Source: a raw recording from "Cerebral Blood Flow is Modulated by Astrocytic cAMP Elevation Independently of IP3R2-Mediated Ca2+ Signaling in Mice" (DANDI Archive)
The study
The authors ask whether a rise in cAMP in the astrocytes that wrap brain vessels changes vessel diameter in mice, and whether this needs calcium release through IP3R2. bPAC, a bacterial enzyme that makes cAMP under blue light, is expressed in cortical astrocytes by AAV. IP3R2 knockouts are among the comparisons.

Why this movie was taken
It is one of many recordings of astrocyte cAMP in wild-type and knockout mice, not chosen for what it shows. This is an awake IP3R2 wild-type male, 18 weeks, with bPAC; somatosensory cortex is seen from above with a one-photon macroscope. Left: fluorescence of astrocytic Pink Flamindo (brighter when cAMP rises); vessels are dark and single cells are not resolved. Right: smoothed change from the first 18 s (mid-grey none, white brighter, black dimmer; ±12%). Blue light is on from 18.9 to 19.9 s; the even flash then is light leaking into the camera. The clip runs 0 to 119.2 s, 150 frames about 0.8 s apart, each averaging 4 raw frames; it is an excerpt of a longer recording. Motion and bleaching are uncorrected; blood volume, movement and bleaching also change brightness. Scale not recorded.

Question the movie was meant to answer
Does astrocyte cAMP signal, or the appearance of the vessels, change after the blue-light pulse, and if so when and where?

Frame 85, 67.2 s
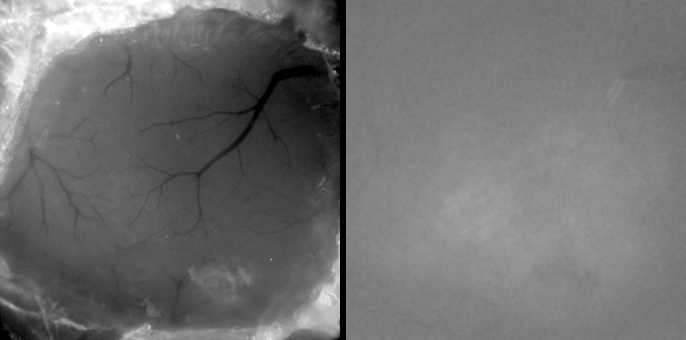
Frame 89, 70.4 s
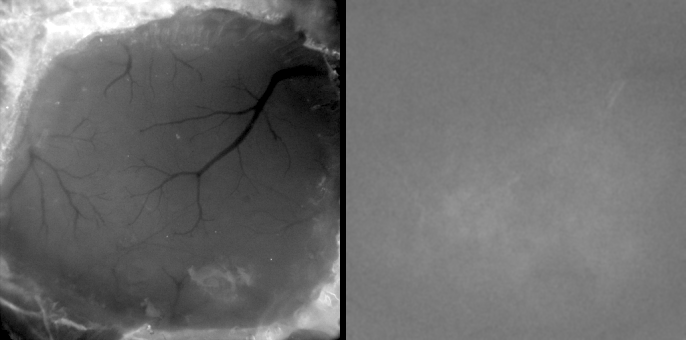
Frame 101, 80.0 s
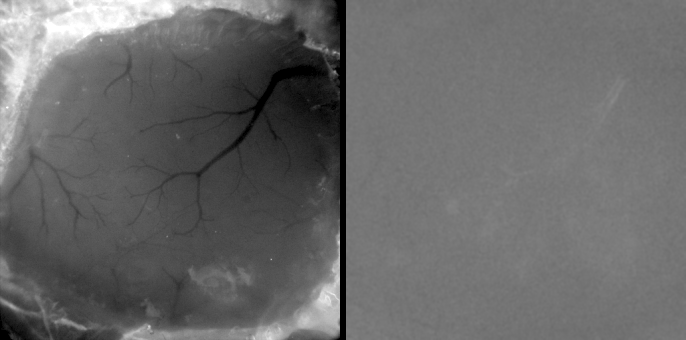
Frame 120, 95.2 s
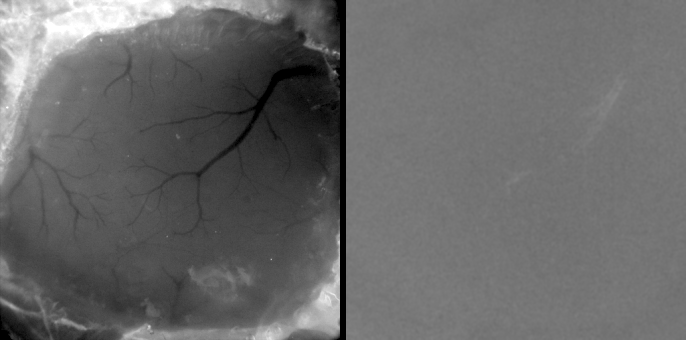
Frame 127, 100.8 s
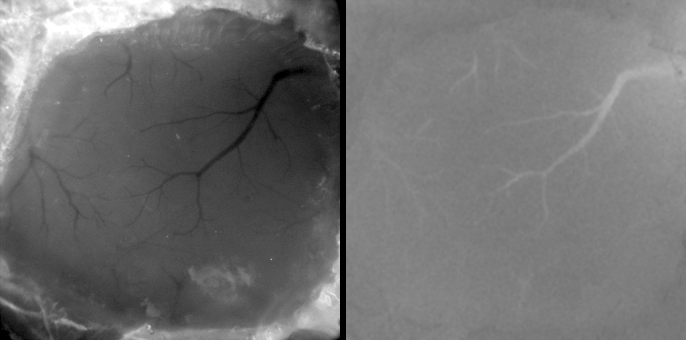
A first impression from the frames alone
One short vessel segment stays brighter, and measures narrower, while the trunk next to it goes the other way. Frames: a short segment beyond the lower fork is picked out at about 64 s, again at 70.4, 80.0, 81.6 and 91.2 s, and in most sampled frames from 95.2 to 119.2 s. It keeps its place between the wider vessel swings. At 104.0, 108.8 and 119.2 s the adjoining lower trunk is darker than baseline while this segment stays bright. The earlier measurement gave a branch about 7% narrower and a lower trunk about 3% wider at the end. Inference: opposite, sustained signs in adjacent segments are hard to get from global blood volume, bleaching or a focus change. A local narrowing, a local change in red-cell content, or a small lasting sideways displacement of this branch could do it. The segment is the trunk branch closest to the strongest cAMP signal, so a delayed local vascular effect of astrocyte cAMP is possible. It is not established: the segment cannot be judged well while the tissue is bright, and there is only one trial.

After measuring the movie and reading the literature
One short vessel stretch switches between two widths
In one mouse a short stretch of a surface brain vessel slowly became thinner and paler after a light pulse while most of its neighbours did not, but in the other recording of that mouse the same stretch started thin and became wider after the same pulse, so this is not a fixed response to the astrocyte signal and its cause is unknown.

What cannot be tested comes first. No sham or bPAC-negative movie is among those listed, the vessel's type and the order and spacing of the two recordings of this mouse are unknown, and the pre-light window is 18 s. Cause is therefore open.

The observation holds. One branch stretch, about 25 pixels long and some 13 pixels beyond the lower fork, loses darkness while the vessel on its trunk side does not. After registration its core is 7% narrower, 9% shallower and 16% smaller in absorbing area at the end, in odd and even frames alike. It does not move sideways. The change is a ramp that begins within about 10-25 s of the pulse. Among 19 pieces it departs most, though a piece beside the clipped trunk is close, and a coarser scan ranks it only third and fourth of 41. The trunk's opposite trend is weak, limited to its lower part.

Local narrowing, one of the reader's options, is supported. Simulated loss of absorption or added glow leaves width unchanged, blur widens, and sharpening conserves area. Narrowing alone does not explain the lost depth, so blood content or vessel thickness probably changes too.

A fixed delayed effect of astrocyte cAMP is not supported. In the other recording of this mouse, with a larger cAMP rise, the same segment widens (0 of 1 repeats). It departs most of 19 pieces there too, in the opposite direction. Its state at the end of the main movie resembles its state at the start of that recording, before the pulse there, and the converse comparison also matches. Within the main movie a stretch nearer the cAMP peak changes less.

The simplest account is a pial segment that moves between two levels of tone largely independently of its neighbours. That it does so without light is inference: no switch occurred in either 18 s baseline, and both changes followed a pulse. A pulse-triggered, state-dependent response thus remains possible. This concerns one segment in one mouse; in four movies of other subject ids the largest late outliers are 6-8%, so modest departures are common. Frame averaging and resizing treat all vessels alike; the excerpt leaves recovery unknown.

The source paper was not found in the open collection. The nearest paper opened, PMC10487464, used spontaneous diameter changes to recognise arterioles and saw light-evoked dilation in controls. What is left as new is small: one segment with matched states and opposite changes across two recordings. Its use is a caution against reading one trial as a response.

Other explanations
1. Red-cell content, oxygenation or streaming without calibre change (about 12%). For: depth falls more than calibre alone gives; blood absorbs near 560 nm (established knowledge). Against: scaling absorption by 0.85 leaves width unchanged, measured -6.9% and +5.8%; the change does not continue to the fork.
2. cAMP-triggered, state-dependent change of this segment (about 12%). For: 2 of 2 changes follow the pulse; main baseline flat to slightly opposite. Against: opposite sign, onsets about 27-45 s vs about 71-94 s (fits), no dose or distance relation, no control.
3. Local optical change above the vessel (about 8%). For: compact patch including side twigs. Against: simulated blur lowers depth but raises width; simulated glow leaves width unchanged; sharpening narrows width but raises depth and conserves area, whereas area falls 16%.
4. Motion, global focus, bleaching, blood volume, clipping or processing (about 2%). Registration, centre line and neighbours argue against these. Averaging 4 raw frames and resizing act on all vessels and all times alike; jitter was equal early and late (SD 0.011-0.016 px). The excerpt could hide the longer course (raw frames 231-830 of 1600), so whether it recovers is unknown.

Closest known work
PMC10487464 (passages opened; nearest): thinned skull, awake mice, somatosensory cortex, macroscope, blue light on astrocytes expressing opto-GPCR. Arterioles were recognised partly by spontaneous diameter dynamics over 10 minutes; control mice also dilated to the light. Differs: Gq not cAMP, plasma label, early dilation over 0-10 s; no single segment changing against its neighbours in the passages read.
PMC8395146 (passages opened): focal, bottleneck and pearl-string constrictions of pial arterioles after subarachnoid haemorrhage; pathological and much larger, sham changes negligible.
PMC12096159, PMC10942987 (abstracts only): spontaneous arteriolar vasomotion in mouse cortex.
PMC5544736 (abstract only): Pink Flamindo peaks at 567/590 nm.
Left as new: one segment of one mouse in two matched relative states across two recordings, with opposite changes after the same pulse.

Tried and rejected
Registration, global and local: patch stays. Margin and centre-line tests for displacement: rejected. Simulated absorption loss, added glow, blur and sharpening on the baseline profile: none alone gives the measured width and area change. Upper-trunk width: unusable, clipped. Kymograph percentages beyond about 90 px along the path: discarded, too little contrast. Blind scan of six movies: segment stands out but not alone. Dose and distance to cAMP peak: no relation. The core was chosen after seeing the late map, so its rank of 1 of 19 in the main movie is not an independent test; the rank in the second recording used the same segment, outlined from the main movie, though that movie had also been viewed.

